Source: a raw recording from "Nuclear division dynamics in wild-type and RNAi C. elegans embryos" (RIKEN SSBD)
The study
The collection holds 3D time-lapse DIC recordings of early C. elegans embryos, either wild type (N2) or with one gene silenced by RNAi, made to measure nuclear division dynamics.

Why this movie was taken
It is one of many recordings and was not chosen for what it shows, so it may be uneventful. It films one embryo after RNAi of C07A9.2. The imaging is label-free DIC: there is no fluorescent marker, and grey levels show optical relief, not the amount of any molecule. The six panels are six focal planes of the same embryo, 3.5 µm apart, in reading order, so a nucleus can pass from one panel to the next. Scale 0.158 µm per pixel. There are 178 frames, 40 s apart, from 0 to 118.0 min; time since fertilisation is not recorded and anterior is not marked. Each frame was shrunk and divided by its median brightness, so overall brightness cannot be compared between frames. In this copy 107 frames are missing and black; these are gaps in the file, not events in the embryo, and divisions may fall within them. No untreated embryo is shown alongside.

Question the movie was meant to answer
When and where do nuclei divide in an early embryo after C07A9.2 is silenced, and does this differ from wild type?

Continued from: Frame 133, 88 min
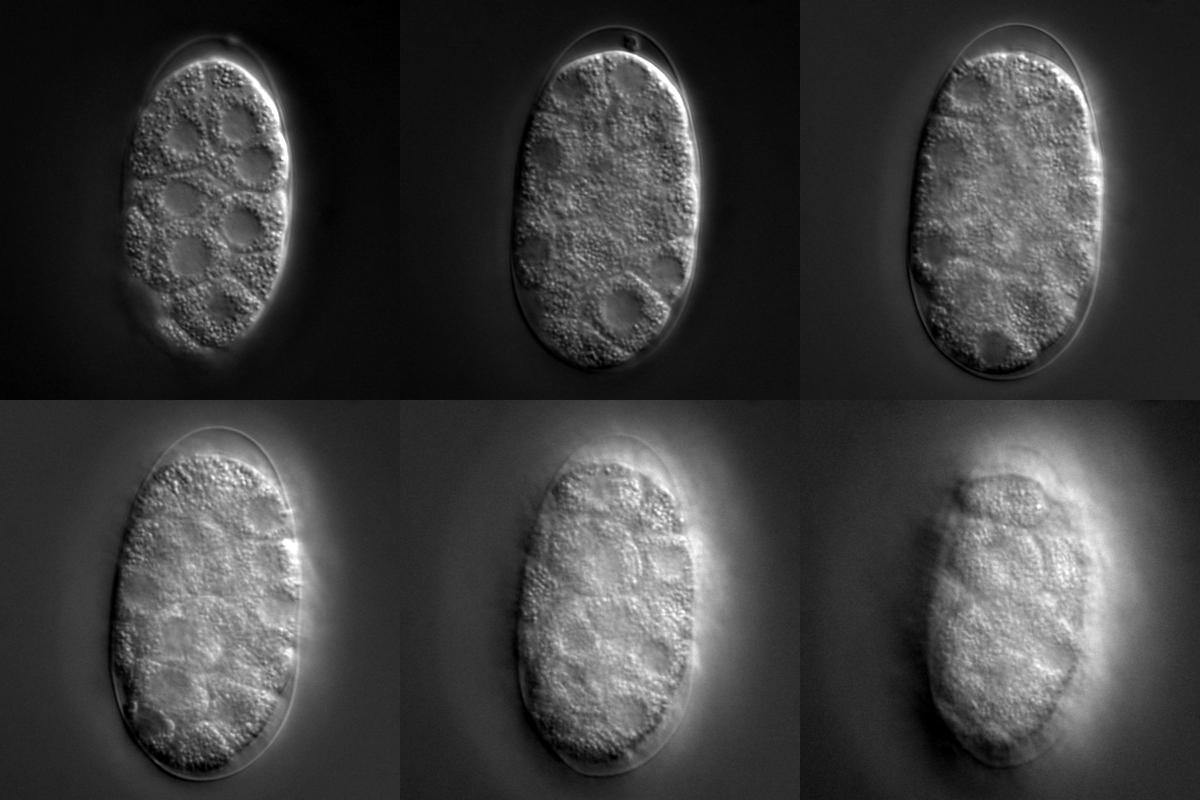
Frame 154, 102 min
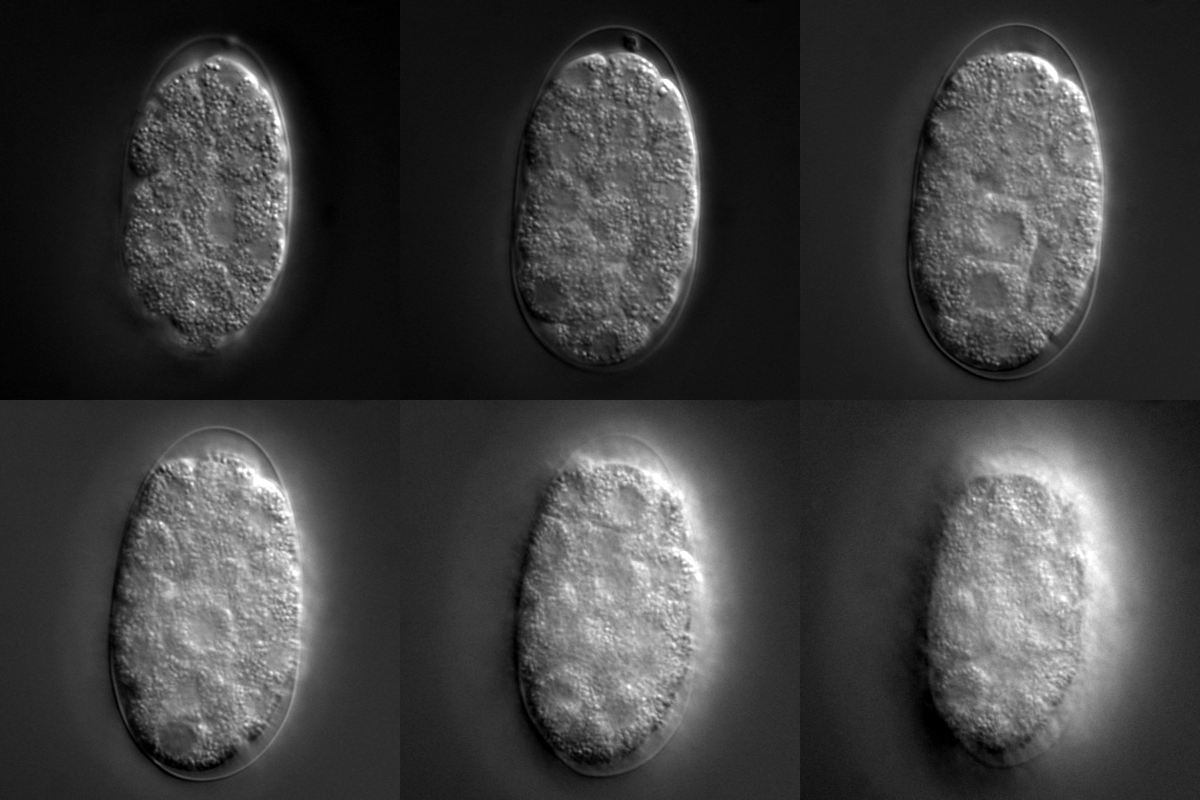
The AB lineage has probably entered its sixth round of division, while two inner cells stay in interphase. At 93–99 min the uppermost plane still holds large, round AB nuclei. By 100 min several are gone or less distinct, and by 102 min little remains except one elongated outline in granular cytoplasm. Small clefts and a bulging cell along the margin fit mitotic rounding or furrowing. About 30 min separates this round from the last, against about 23–25 min in three wild-type recordings and about 25 min in another embryo given the same RNAi. This cycle is therefore longer than usual, but one embryo of unknown temperature cannot tie that to C07A9.2. The posterior C daughter loses its nucleus earlier, by 96–99 min.

The presumptive Ea and Ep have moved inward. Ea's nucleus goes from about 12 to 17.5 µm from the ventral surface between 88 and 102 min, and Ep's from about 11.5 to 14 µm. By 99 min the two lie one behind the other inside the posterior half as large, sharply bounded cells with intact nuclei. In wild type, Ea and Ep pause for about 40 min (PMC4152275) and go inside by actomyosin-driven apical constriction; neither actomyosin nor the closing of the surface over them is resolved here. A pure roll would not carry nuclei this far from the surface.

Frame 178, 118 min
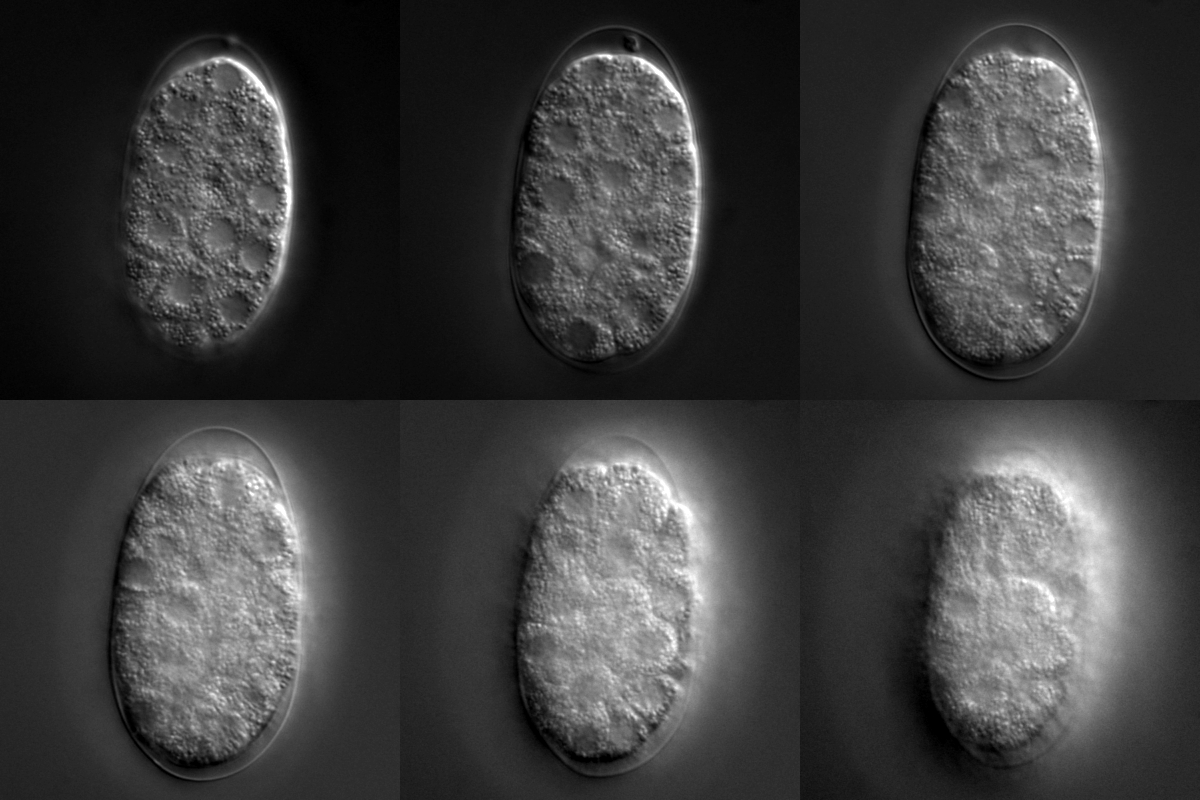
The AB lineage has completed its presumed sixth round of division and is back in interphase, probably taking the embryo to around 50 cells, although inner cells cannot be counted. At 105 min, surface clefts and patchy nuclei still fit cells rounding or leaving mitosis, and re-formed nuclei appear from 109 min. By 115 min, many small, round nuclei fill the upper planes and persist at 118 min, supporting the earlier mitotic reading. They are smaller and more closely packed than the 88 min nuclei, as expected when cleavage partitions cytoplasm without growth. The upper surface smooths as cells flatten, while a rounded deep cell with a curved border may be in mitosis.

The two presumptive E daughters keep their nuclei inside the embryo until 109 min, some 45 min after E divided. Ea's outline is then lost by 111 min and Ep's by about 115 min, when a large rounded cell without a crisp nucleus occupies Ep's place. Both are probably entering mitosis inside, Ea first, though no furrow is resolved. This pause is roughly the 40–42 min known for wild type (PMC4152275), and far from an early division. A nucleus near the posterior pole persists, perhaps in P4 or D.

Division has therefore continued to the end without an RNAi arrest, but gaps and the single embryo leave the cause of its slow late AB cycle untested.

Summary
The embryo divides without growing. PAR polarity offsets spindles to make unequal daughters, while lineage-specific clocks and cell contacts set when and where each cell divides. The apposed pronuclei (0 min) gave way to an unequal cleavage into AB and P1 by 8 min. AB furrowed at 21–22 min and P1 a few minutes later, giving a four-cell diamond by 29 min. ABa and ABp divided together at about 36–38 min on skewed spindles, EMS by 42 min and P2 by 46 min.

The AB cells divided together again at 52–53 min, at 71–74 min and around 102 min. Their intervals lengthened from about 16 to 19 to 30 min as nuclei became smaller and more numerous. MS and E divided at about 61–64 min, C at 67–71 min and P3 at about 73–74 min. Presumptive Ea and Ep then stayed in interphase, moved inward and entered mitosis only at about 110–115 min. By 118 min the embryo probably held around 50 cells, mostly in interphase at the surface. Later lineage names are inferred from position.

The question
The movie answers this partly. Division times and positions are clear to about the eight-cell stage: 8 min (zygote), 21–24 (AB, then P1), 36–38 (ABa/ABp), 42 (EMS) and 44–46 (P2). Frames at 29 and 42 min show the layout best. The later AB rounds are bracketed to within a few minutes, but deep divisions cannot be counted.

Order, asymmetry and geometry match wild type. The pace does not quite: from AB furrowing to the 53 min AB round took 32 min, against about 28 min in two wild-type recordings of the same collection, and the AB cycle ending near 102 min took about 30 min, against 23–25 min in three. A second embryo given the same RNAi ran near the wild-type pace in both (at most about 29 min, and about 25 min). The slowness is therefore real in this embryo but not reproducible enough to blame on C07A9.2; temperature is not stated and knockdown is not measured. Maternal protein could also hide a loss.

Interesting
1. Presumptive Ea and Ep kept intact nuclei for about 45 min after E divided, while two nuclei taken as MSa and MSp, born at the same time, were lost by about 88 min. They also moved from about 10 to 14–17.5 µm from the ventral surface. Wild-type Ea and Ep cycle for 40–42 min against 22–24 min for MSa and MSp, and in mutants that fail to make gut the E daughters tend to divide early and do not start gastrulation (PMC4152275). So enough correctly spliced gut-specifying mRNA was probably made. Confidence is moderate: the nuclei were followed across gaps, without a lineage marker. Test: combine an end-3 or elt-2 reporter, lineage tracing and intron-retention measurements with confirmed knockdown.

2. The cells appeared to roll inside the shell at 46–49 min while the polar body stayed put. Cortical flow, division forces or mounting pressure could drive this. Confidence is moderate that it happened, low on cause. Test: track membranes and cortical myosin with and without compression, in control and RNAi embryos.

3. The late AB cycle was about 20–25% longer than in wild-type recordings, somewhat more than the slow pace of the early divisions. A growing need for new, spliced transcripts could do this; so could temperature or individual variation. Confidence is fairly high for the timing, low for any RNAi effect. Test: time many C07A9.2 and control embryos at one fixed temperature, with knockdown confirmed.

